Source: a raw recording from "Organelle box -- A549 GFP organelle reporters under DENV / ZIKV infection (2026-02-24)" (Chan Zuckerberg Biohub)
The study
Live human lung adenocarcinoma cells (A549), each well carrying one GFP-tagged organelle marker, were imaged in 3D every 6 h on a spinning-disk confocal, uninfected (two wells) or after dengue or Zika virus was added.

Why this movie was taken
It is one of 9 fields of the Zika well D5 with the RAB11A marker, part of a systematic collection and not chosen for what it shows. Left panel: GFP-RAB11A (recycling endosomes), a maximum projection that may not span the cells' whole depth, shown with gamma 0.7 and fixed contrast; the brightest parts can saturate. Right panel: the same field in label-free phase, one plane, reconstructed from brightfield. Four frames, at 0, 6, 12 and 18 h after the first; filming began a few hours after virus was added, exact delay and dose not given. 0.352 µm per pixel. No channel reports which cells are infected. No correction for bleaching, drift or focus was added. Cells can move, divide or detach unseen between frames. Fields of one well may overlap and are not independent replicates.

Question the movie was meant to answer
Do the distribution and brightness of the RAB11A signal, or the shape and number of the cells, change over 18 h in a Zika-exposed well, and does any change differ from uninfected wells?

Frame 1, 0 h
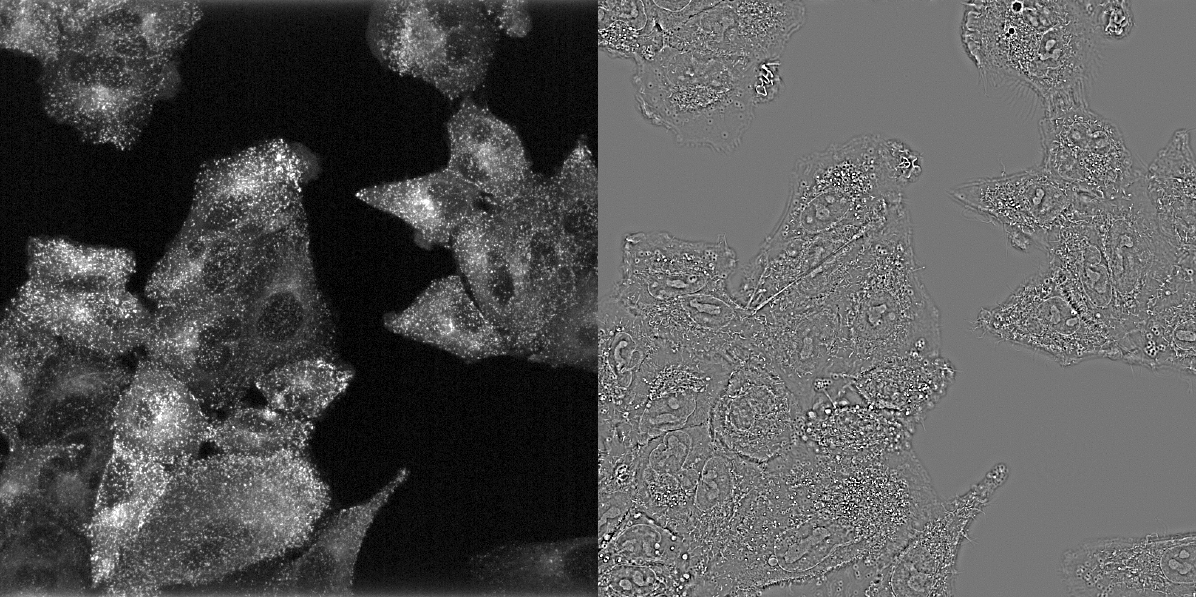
These A549 cells are running their recycling pathway, in which RAB11A, a small GTPase, in its GTP-bound form recruits motors and tethers that return internalised receptors and membrane to the surface. In other cells, RAB11 endosomes may be widely scattered or gathered around the centrosome, depending on motor transport (PMC9124743). The marker fits that here: many cells hold a brighter juxtanuclear cluster, with hundreds of separate puncta spread through the cytoplasm and concentrated at some free edges and pointed tips. The diffuse haze between puncta is probably cytosolic RAB11A plus unresolved vesicles. Cells differ widely in brightness, which probably reflects reporter level and cell thickness as much as trafficking.

Zika virus replicates on ER membranes (PMC6971992) and leaves through the secretory pathway. Some other RNA viruses, such as a coronavirus, compact the RAB11 compartment beside the centrosome and probably leave through it (PMC9124743); whether Zika does so is open. The experiment asks whether infection redistributes this compartment or damages the cells.

A few hours after virus addition, most cells look healthy: they lie flat in islands with open space between them, and phase shows intact nuclei with nucleoli and granular cytoplasm. A few islands carry a small lobe at their free edge, strongly wrinkled in phase but joined to the cell and filled with faint, smooth GFP. These are probably ruffled or folded margins; dying fragments are less likely but cannot be excluded. Nothing identifies infected cells, and this is not a pre-infection baseline, so the cell-to-cell differences cannot yet be attributed to Zika.

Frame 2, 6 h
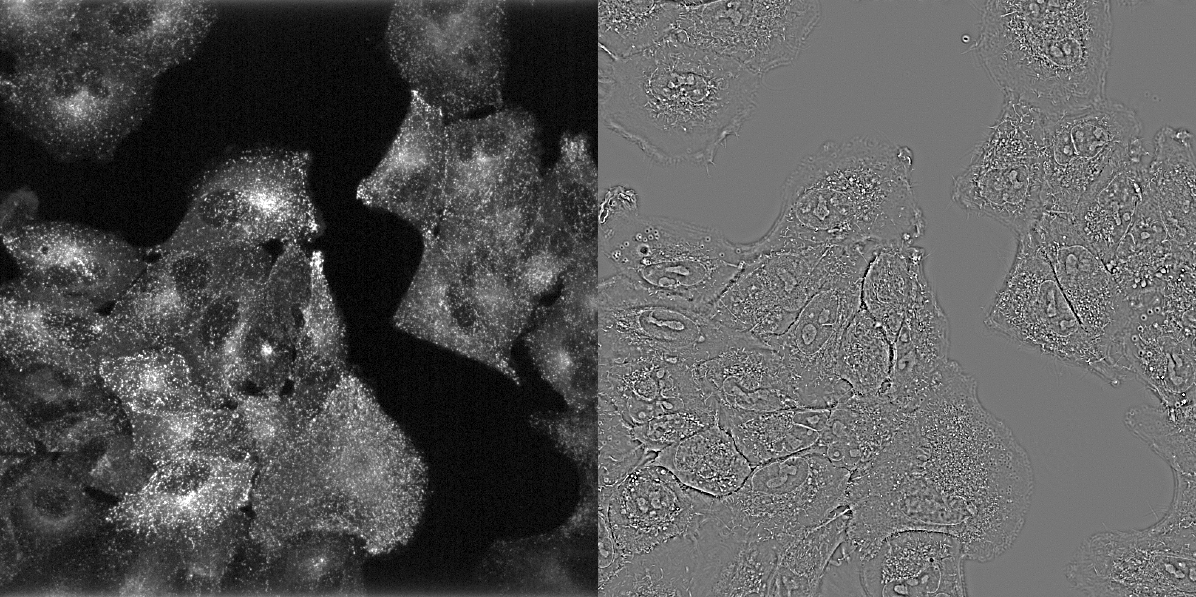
The A549 cells keep migrating, spreading and packing together, with no widespread damage six hours on; cells now cover about 72% of the field, up from 62%. The island's large cell now pushes a broad, thin lamella into open space. Across the gap, the tapered cells have filled out into a more continuous sheet. Phase shows sharper cell borders, some beside narrow gaps, probably where neighbours press together or pull on each other. The central island looks more crowded, but division and migration between frames cannot be separated.

RAB11A remains on discrete vesicles, so the recycling compartment has not collapsed. Its arrangement varies by cell: the spreading cell has fine puncta throughout and along its free margin, a narrow cell concentrates them at its tip, and one dim cell has a compact bright focus, probably recycling endosomes gathered near the microtubule-organising centre. Juxtanuclear clusters existed at 0 h and are common in the uninfected wells, so they are not evidence of Zika. The wrinkled lobes seen at 0 h have flattened, shrunk or gone, while a similar one has appeared at the margin of another cell. That turnover fits edges that ruffle and respread better than accumulating dead cells.

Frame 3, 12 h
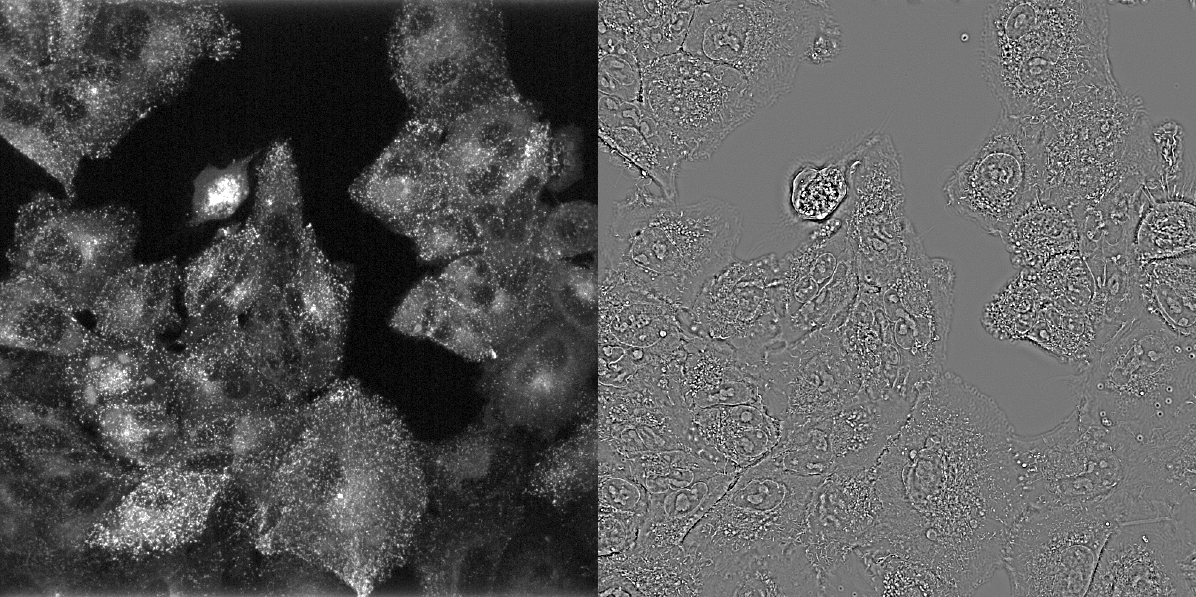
The A549 cells go on spreading and closing the gaps between islands, now covering about 81% of the field. The large cell now touches thin, dim cells that span the lower part of the gap, and the upper-left group sends a tapered process almost to the central island. Closure is not uniform: at the tip of the right island a cleft has opened between cells that have become thick and coarsely granular with beaded margins, a sign of local contraction or stress. Two thick neighbours farther back, with short retraction fibres, may be recent daughters still spreading, though no division was seen.

The clearest departure is one compact cell at the island's upper free edge, near the broad, flat cell seen at 6 h and possibly that same cell. Phase shows it thick and coarsely granular, with fine fibres probably left by retraction and a small fragment beneath it, and its RAB11A is packed into a saturated central mass. Contraction could crowd existing vesicles this way without new RAB11A. Early death, detachment or rounding for division could explain it; rounded cells also appear in uninfected wells, so Zika cannot be inferred from one cell.

One island cell now holds several smooth GFP-RAB11A bodies, roughly 3–5 µm across, with no matching vesicle in the phase plane; they may be swollen endosomes, engulfed debris or protein aggregates. Elsewhere puncta persist, so recycling endosomes show no field-wide redistribution. The dim cell's compact focus can no longer be identified.

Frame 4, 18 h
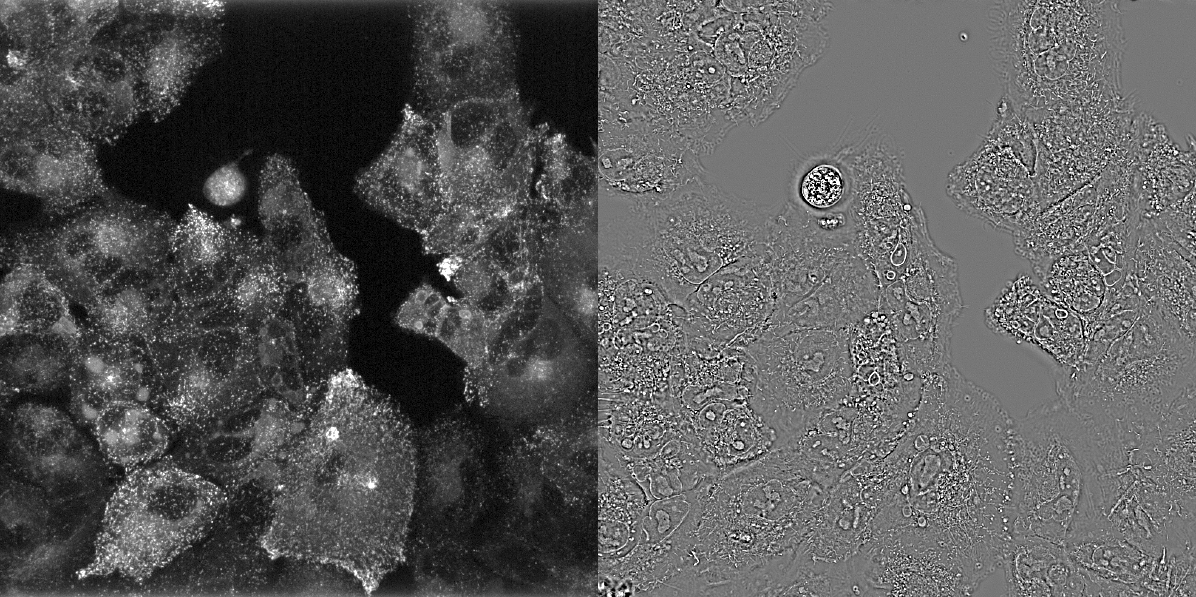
The compact cell at the island's edge has failed to respread: it is now a smooth sphere about 14 µm across with coarse granules, the small fragment still beside it. Remaining rounded at two frames six hours apart and shrinking, with no daughter pair, favours death or detachment over ordinary mitosis. Its RAB11A has lost the saturated core and is more even, probably because the central cluster dispersed, protein was lost, or the cell rose out of the imaged depth. A similarly dense rounded body occurs in an uninfected well, so this fate is not specific to virus.

Vacuolation is now the main change, and it affects several cells. One island cell is packed with large phase vesicles while its RAB11A is dim; another holds an oval vesicle several µm long, and clear loops cluster inside the right island. The granular cells at that island's tip have dark voids outlined by RAB11A, and one RAB11A shell about 4 µm wide coincides with a phase vesicle, so some vacuoles may be endosomal. Coarsely granular cytoplasm covers about 19% of the cell area, against 11% at 12 h. Zika can trigger ER-derived vacuoles in other cells (PMC6971992), but stress or swollen endosomes could also explain these.

The large cell has a new, bright, lobed RAB11A cluster about 4.5 µm across with small dark centres, perhaps vesicles massed around engulfed or swollen compartments; no phase vesicle coincides with it. A larger saturated patch sits on a thin free edge of the right island, as also happens in an uninfected well. The smooth bodies persist, now in two neighbouring cells.

Most cells still keep dispersed puncta, and the upper-left group has joined the central island, but covered area barely rises.

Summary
A549 cells sort internalised membrane and receptors into RAB11A-bearing recycling endosomes, which motors carry toward the surface. At 0 h, the cells held scattered puncta, with juxtanuclear clusters in many cells and accumulations at some free edges. By 6 h, a large cell had spread a broad lamella and its neighbours had packed together. By 12 h, cells were closing most gaps, while one edge cell had contracted around a saturated RAB11A mass and cells at the right island's tip had become thick and granular. By 18 h the edge cell was a smooth 14 µm sphere with more even signal, more consistent with death or detachment than ordinary mitosis. Several cells were then vacuolated, some with RAB11A around the voids, and the large cell held a bright, lobed RAB11A cluster. Most cells nevertheless stayed spread and kept dispersed puncta, so recycling endosomes persisted as a compartment. If infection was under way, it caused no field-wide collapse of that compartment or of the cell layer by 18 h. Without an infection marker, responding and uninfected cells cannot be told apart.

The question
Partly. RAB11A shows no uniform redistribution over 18 h and no clear difference from uninfected wells: puncta per cell area fall about 14% here, with little change in a second Zika field and falls of up to 12% in four uninfected fields. Mean brightness within cells falls about 15% here, rises slightly in the second Zika field, and changes between +1% and −10% in the uninfected fields, so it shows no consistent Zika effect; bleaching, focus and uneven expression also act on it. Juxtanuclear clusters, rounded cells and saturated edge patches all occur without virus. Cells spread from about 62% to 82% of the field, slowing after 12 h, against 88–97% at 18 h in the uninfected fields; the second Zika field reached 95%, so slow closure is not a consistent effect either. Cell shape and texture differ most. Coarsely granular or vacuolated cytoplasm rises from about 8% to 19% of cell area here and from 11% to 29% in the second Zika field, while the four uninfected fields stay between about 4% and 14% with no comparable rise. That suggests a Zika-associated change, but it is one Zika well, fields may overlap, focus affects the measure, and one cell in the second field was already vesicle-packed at 0 h. Cell number was not measured, because cells enter, leave and may divide unseen.

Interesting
1. Vacuolated cells at 18 h differ: RAB11A outlines voids at the right island's tip, with one shell matching a phase vesicle, but is dim in the most vacuolated cell. The vacuoles may have different origins, endosomal or ER-derived, or the dim cell may simply express less reporter. The excess over uninfected wells is moderately supported, the origins low confidence. Test with ER and LAMP1 markers, Zika envelope staining and replicate wells.

2. The large cell's roughly 4.5 µm RAB11A cluster at 18 h, with small dark centres, could be recycling vesicles around an engulfed body or swollen endosomes. Its presence is clear, but no phase vesicle coincides with it and its identity is uncertain. Test with single z-planes, minute-scale imaging, and EEA1, LAMP1 and dead-cell labels.

3. RAB11A puncta concentrate at some free edges and tips in every frame, but sparsely at others, and do so in uninfected wells too. This may reflect local delivery of adhesion receptors, or vesicles crowded by retraction or thickness. The pattern is fairly secure, its function a guess. Test by tracking vesicles and edge motion with a membrane marker, imaging integrin recycling, and expressing dominant-negative RAB11A.

